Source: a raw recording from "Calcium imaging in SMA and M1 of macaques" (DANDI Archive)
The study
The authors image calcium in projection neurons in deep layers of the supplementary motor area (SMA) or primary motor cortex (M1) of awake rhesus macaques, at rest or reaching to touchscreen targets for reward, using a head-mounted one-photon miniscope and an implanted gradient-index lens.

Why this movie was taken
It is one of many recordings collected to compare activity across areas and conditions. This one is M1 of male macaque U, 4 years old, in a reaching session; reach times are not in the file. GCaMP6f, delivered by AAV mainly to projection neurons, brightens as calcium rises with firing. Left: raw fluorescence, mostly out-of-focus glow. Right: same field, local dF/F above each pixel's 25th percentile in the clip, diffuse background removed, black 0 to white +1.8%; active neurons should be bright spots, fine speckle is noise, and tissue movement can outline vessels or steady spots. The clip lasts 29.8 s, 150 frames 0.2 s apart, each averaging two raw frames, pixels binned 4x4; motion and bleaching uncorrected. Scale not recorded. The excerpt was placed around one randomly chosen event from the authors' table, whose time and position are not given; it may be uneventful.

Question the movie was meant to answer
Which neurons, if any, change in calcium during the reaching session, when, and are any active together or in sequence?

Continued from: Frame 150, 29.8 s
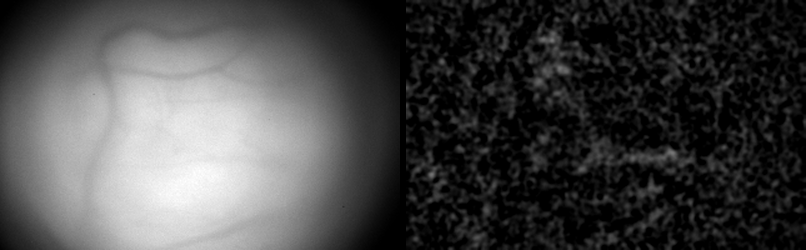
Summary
Deep-layer projection neurons carry M1 output to the spinal cord, brainstem and striatum. When they fire, calcium enters and GCaMP6f brightens quickly, then fades as calcium is cleared. In this clip such events were sparse and mostly weak. The clearest was a compact patch beneath the upper vessel: abrupt onset at 26.4 s, then stationary decay to about half by 27.0 s and into noise by 27.6 s. The same place rose weakly at 3.0 s and at 25.4–25.6 s. A broader source between the two lower vessels probably fired at about 1.0–1.8 s, and glow returned there weakly at 15.0 and 16.0–16.6 s. A patch just beyond the upper vessels' convergence rose at 1.0 and 12.6–13.4 s. Patches on the long left vessel below its junction behaved partly like a cell at 20.4–21.2 and 25.4–27.0 s, but are centred on the vessel.

Much of the rest was vascular. The middle vessel brightened (13.4–14.8, 20.2–21.6, 24.0–25.6 and 29.8 s) and darkened symmetrically about its own axis, so changing blood content or calibre is likelier than tissue shift. Bright features ran along fine dark vessels: outward from the left vessel (3.2–4.8, 9.0–10.8 and 14.4–15.4 s) and, repeatedly, into the middle vessel. The central patch of 3.8–5.0 s peaked as one of these arrived, so it is no longer a good neuronal candidate.

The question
The movie answers this partly. One probable neuron, beneath the upper vessel, shows a convincing calcium rise at 26.4 s and two weaker ones. The source between the lower vessels is the next best; the others are weaker. The patch below the left vessel's junction overlaps the 26.4 s burst, but it was already raised and may be vascular, so joint activity is not established. Tissue enclosed by the upper vessels and the patch beyond their convergence rose and fell together near 18.8 s and again around 22–24 s. This covariation is real but slow, and may be shared blood volume rather than firing. No sequence is supported: the features that moved in order were in vessels. Without reach times, no event can be tied to movement. Quiet tissue does not prove silence, because in population imaging of mouse cortex most one- and two-spike events go undetected (PMC8060029).

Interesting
1. Packets repeatedly travel through a fine vessel from the left vessel, at roughly a third of the field's width per second, and through another into the middle vessel in one or two frames. Plasma gaps or clustered red cells are the likely cause, as moving cells make slanted streaks in space-time images (PMC3684769). I am fairly confident. The left vessel may then supply, and the middle one drain, this tissue; a plasma dye and faster imaging would test it.

2. The middle vessel slowly alternates between darker and brighter over several seconds, out of step with the upper vessels. Vessel shadows in brain fluorescence deepen on dilation and lighten on constriction (PMC11023696), so vasomotion or changing blood volume is plausible, and somatic firing is not the cause. Calcium-independent reference imaging with pulse and respiration records would separate the possibilities.

3. The cell beneath the upper vessel rose weakly at 25.4–25.6 s, then nearly three times as strongly at 26.4 s. It is distinct from the steady glow at 23.4–24.8 s, about three patch widths away. It might add spikes across phases of one reach, but confidence is low. Source extraction across the session, aligned to reach times, would test it; simultaneous electrophysiology could confirm the spiking.

